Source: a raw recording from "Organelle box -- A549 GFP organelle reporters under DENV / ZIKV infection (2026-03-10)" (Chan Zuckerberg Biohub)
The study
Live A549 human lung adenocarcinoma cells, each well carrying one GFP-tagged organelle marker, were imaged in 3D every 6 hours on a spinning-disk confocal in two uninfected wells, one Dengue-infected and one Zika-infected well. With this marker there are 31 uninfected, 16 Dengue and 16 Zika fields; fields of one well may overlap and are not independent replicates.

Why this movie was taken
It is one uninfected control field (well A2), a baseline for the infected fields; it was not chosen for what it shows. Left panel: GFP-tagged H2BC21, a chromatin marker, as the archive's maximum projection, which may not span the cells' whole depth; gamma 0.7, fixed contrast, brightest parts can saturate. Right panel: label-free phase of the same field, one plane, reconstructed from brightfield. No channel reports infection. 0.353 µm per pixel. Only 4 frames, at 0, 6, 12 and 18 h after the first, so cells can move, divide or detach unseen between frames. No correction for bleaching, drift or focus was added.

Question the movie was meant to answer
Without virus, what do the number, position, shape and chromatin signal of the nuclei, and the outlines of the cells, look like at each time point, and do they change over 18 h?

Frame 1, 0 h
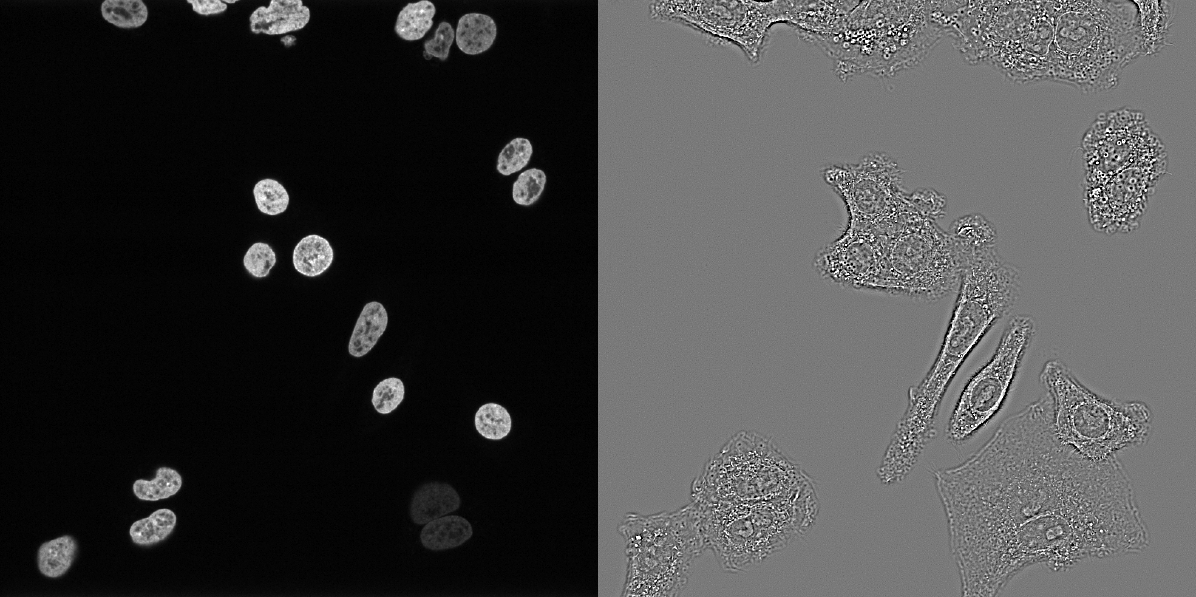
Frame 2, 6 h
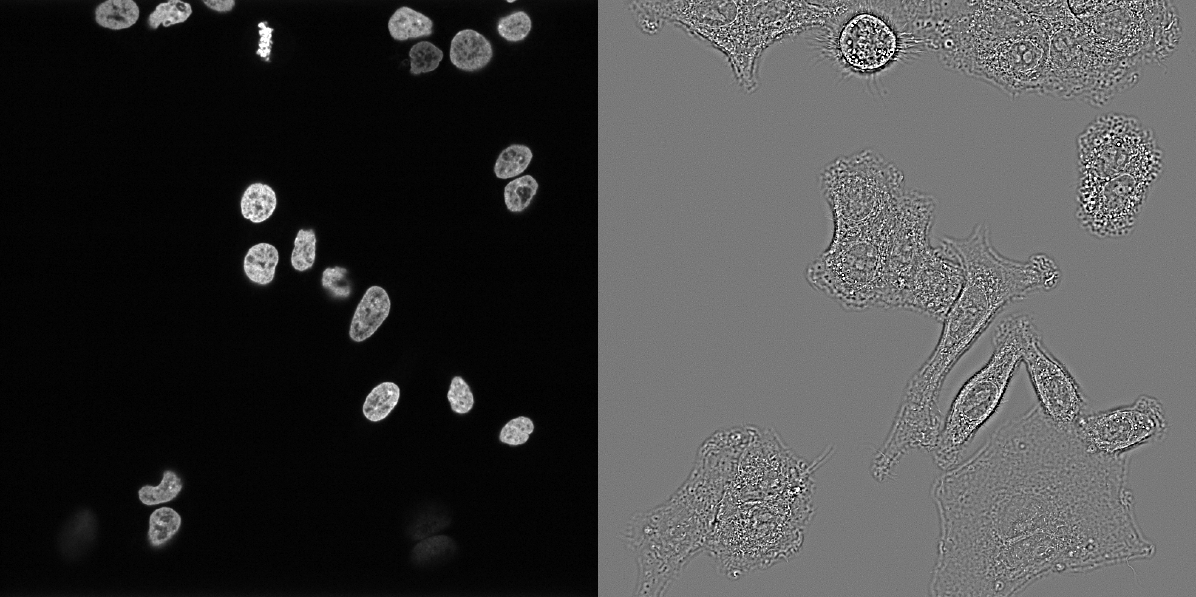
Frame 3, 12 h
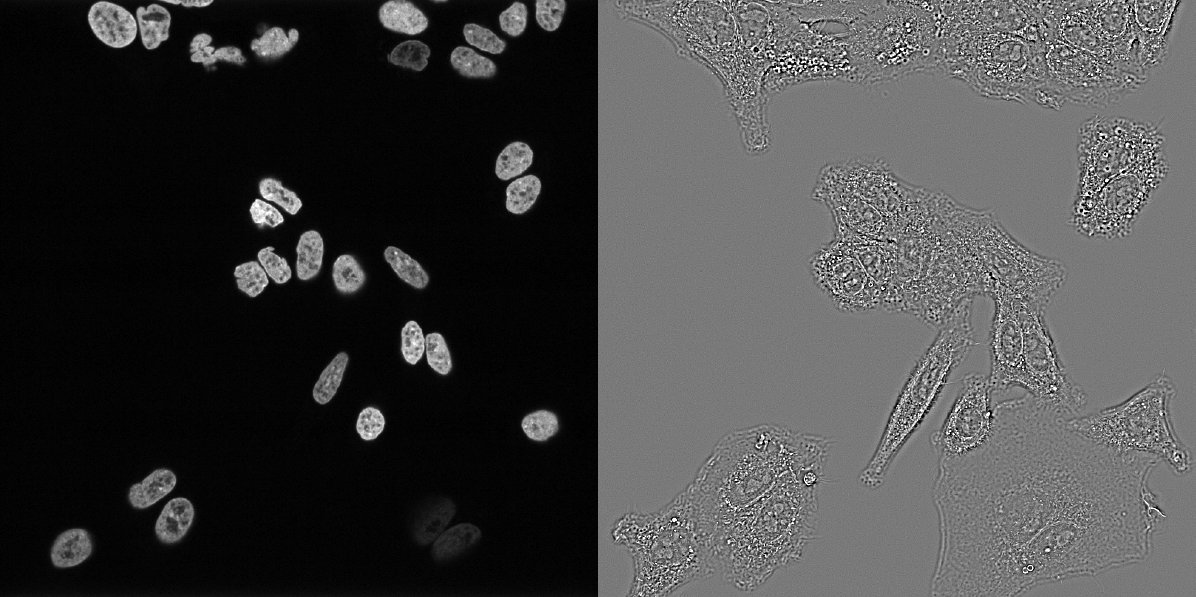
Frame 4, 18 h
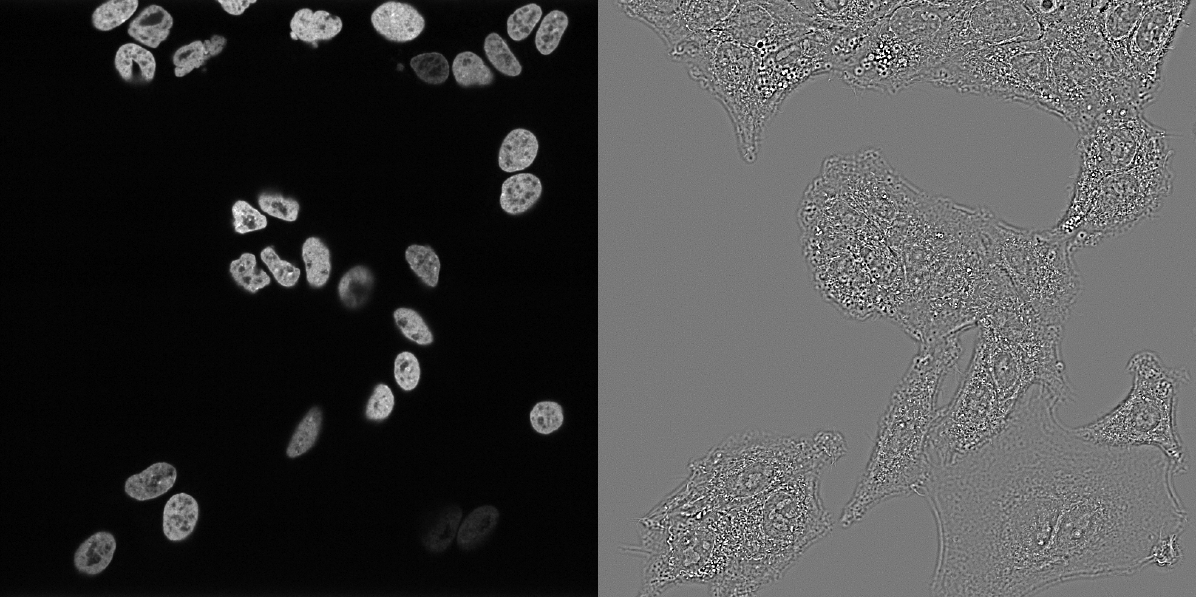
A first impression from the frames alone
Abnormal nuclear architecture probably passes through a metaphase to both daughters and does not resolve within 6-12 h. Seen: a lobed nucleus with a small chromatin body beside it, then a compact plate in a rounded cell at the same place, then two nuclei, one in connected lobes, on either side of the former plate. The plate is upright, so its spindle axis would point toward the positions of the two later nuclei, which independently supports the lineage. Both nuclei remain lobed at 18 h although they have moved apart. Established: lagging or scattered chromosomes can be enclosed separately, and micronuclear chromosomes can missegregate again. Inference: either recurrent missegregation or an inherited envelope/lamina defect could rebuild the same shape in each generation. The alignment seen at 6 h does not exclude segregation errors in anaphase.

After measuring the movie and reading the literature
Misshapen nuclei before and after one cell division
One lung cancer cell with a small extra chromatin body probably divided into two misshapen nuclei, but some nuclei that seem to come from smooth ones are misshapen too, so the film cannot show that the shape was inherited.

The cause of these shapes cannot be tested here: anaphase was not filmed, cells were not tracked between frames, and centromeres and the nuclear envelope are unmarked. What follows concerns one putative lineage.

Before a human cell divides, its chromosomes condense and the nuclear envelope comes apart; each daughter then builds a new nucleus. A chromosome left behind can be wrapped separately as a micronucleus. The first reader proposed that an abnormal A549 nucleus passed through division and that both daughters rebuilt abnormal nuclei.

The images are real. At 0 h a small chromatin body, about 18 µm² and 4% of the visible nuclear signal, lies below a nucleus cut by the image edge. At 6 h there is an upright, compact metaphase plate without bright stray chromatin. At 12 h two irregular nuclei lie nearby. The left has a solidity (filled fraction of its convex outline) of 0.784, about the lowest 3 of 431 nucleus-frames. The result holds at four thresholds.

The description goes too far in places. At 12 h the nuclei are not symmetric about the old plate, the left smooths to 0.912 by 18 h, and the mother's visible outline is only mildly irregular (0.955). Descent is plausible from position, signal and granules, but inferred.

Is an abnormal mother needed? In six hand-picked pairs with putative smooth mothers, 5 of 12 daughters were below 0.93. One pair in this field reaches 0.910/0.911, like the flagged 0.912/0.915. But the evidence is mixed. In the one control with a filmed metaphase and smooth mother, neither daughter was irregular. Both daughters were irregular at first sighting in only 1 of 6 pairs, and stayed or became so in only 1 of 4 followed further. None matched the left nucleus at 12 h. Irregularity therefore does not require an abnormal mother if those inferred lineages hold, yet the flagged pair lies toward the abnormal end, and a segregation error remains a serious rival.

The maximum projection could exaggerate lobing by overlaying bodies and hide chromatin outside its depth; saturation hides detail in the plate; the image edge hides part of the mother; and 6 h sampling could have joined unrelated nuclei. None of these creates the plate or the separate 0 h signal, though the body need not be a micronucleus.

The nearest paper opened, PMC2851613, tracked HeLa cells and reported micronucleated cells passing nuclear disorders to descendants. Micronuclear chromosomes can also align and then missegregate, and micronucleated cells form more new micronuclei without drug. The record mentions none of this. Nothing is left as new beyond one A549 example with inferred descent.

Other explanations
1. Micronucleus-linked missegregation giving lobed daughters (about 30%). For: satellite before, extreme left nucleus and two irregular nuclei afterwards, known biology (PMC6505630, PMC2851613). Against: no anaphase filmed, no off-plate bright chromatin at 6 h, no clear micronucleus afterwards. Untested.
2. Inherited envelope or lamina defect (about 5%). For: both later nuclei irregular, still below 0.93 at 18 h. Against: shapes differ, the left smooths, smooth mothers can precede irregular nuclei. Untested: no envelope marker.
3. Wrong lineage (about 15%): a 12 h or 18 h nucleus came from the sheet above the image edge. For: edge location, 6 h gaps, asymmetry about the plate. Against: summed signal and granule clusters are compatible.
4. Packing, or overlap in the maximum projection: part of the shape effect in any of the above. Crowded sheet beside granules; two overlapping bodies would look like connected lobes. Not excluded.
5. The 0 h body is a detached bud or GFP-containing debris or vesicle: it lies in a granule cluster. Not excluded.

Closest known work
- NEAREST: PMC2851613 (passages opened). HeLa H2B-GFP time-lapse with hydroxyurea: micronucleated cells frequently gave daughters with many disorders, passed to descendants and typically amplified; the micronucleus is hard to trace among condensing chromatids; sometimes neither daughter shows one; cells with buds generally did not have such outcomes. Same: sequence and marker type. Differs: drug, continuous tracking, many cells, HeLa. Left as new: nothing beyond one untreated A549 example with inferred descent.
- PMC7502055 (passages opened): HeLa H2B-GFP, 96 h; micronucleated cells form more new micronuclei per mitosis than micronucleus-free ones, with and without etoposide; 10-20% reincorporate. Counts micronuclei, not lobing.
- PMC6505630 (passages opened): PtK1; micronuclear chromosomes missegregate at the next mitosis, sometimes after aligning at metaphase; micronuclei form in daughters in 41.5%. Photoactivated tracking.
- PMC13761373 (passages opened): MEFs; blebs typically form within 12 h of mitotic exit; many last until the next mitosis.
- PMC10322708: search terms gave no match, abstract only. PMC6051344, PMC9968706, PMC6679434: abstracts only.

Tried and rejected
- Integrated GFP as DNA content to prove lineage: mother cut by the edge, plate saturated, signal varies with frame and focus (right nucleus 414 at 12 h, 680 at 18 h); only consistency can be claimed.
- Tracing the satellite after mitosis: only a tiny speck at 18 h.
- Phase variance to mark granule clusters: saturated across the sheet, so granule inheritance is by eye.
- Automatic listing of bright compact objects to get unbiased divisions: it found the flagged plate and other filmed mitoses but also bright interphase nuclei, and only one filmed mitosis had a measurable smooth mother and two measurable daughters (B2 field 6; 0 of 2 irregular). Divisions in A2 field 5 and B2 field 9 lacked a clear mother or had blurred or merged daughters. So there is no unbiased base rate.
- 18 h horseshoe nucleus as a fragment of the left daughter: 402 at 12 h cannot supply 465+356 without doubling; more likely the large oval neighbour divided unseen (inference).
- Lobed or fragmented nuclei with small bodies in A2 field 5: lineage could not be followed.

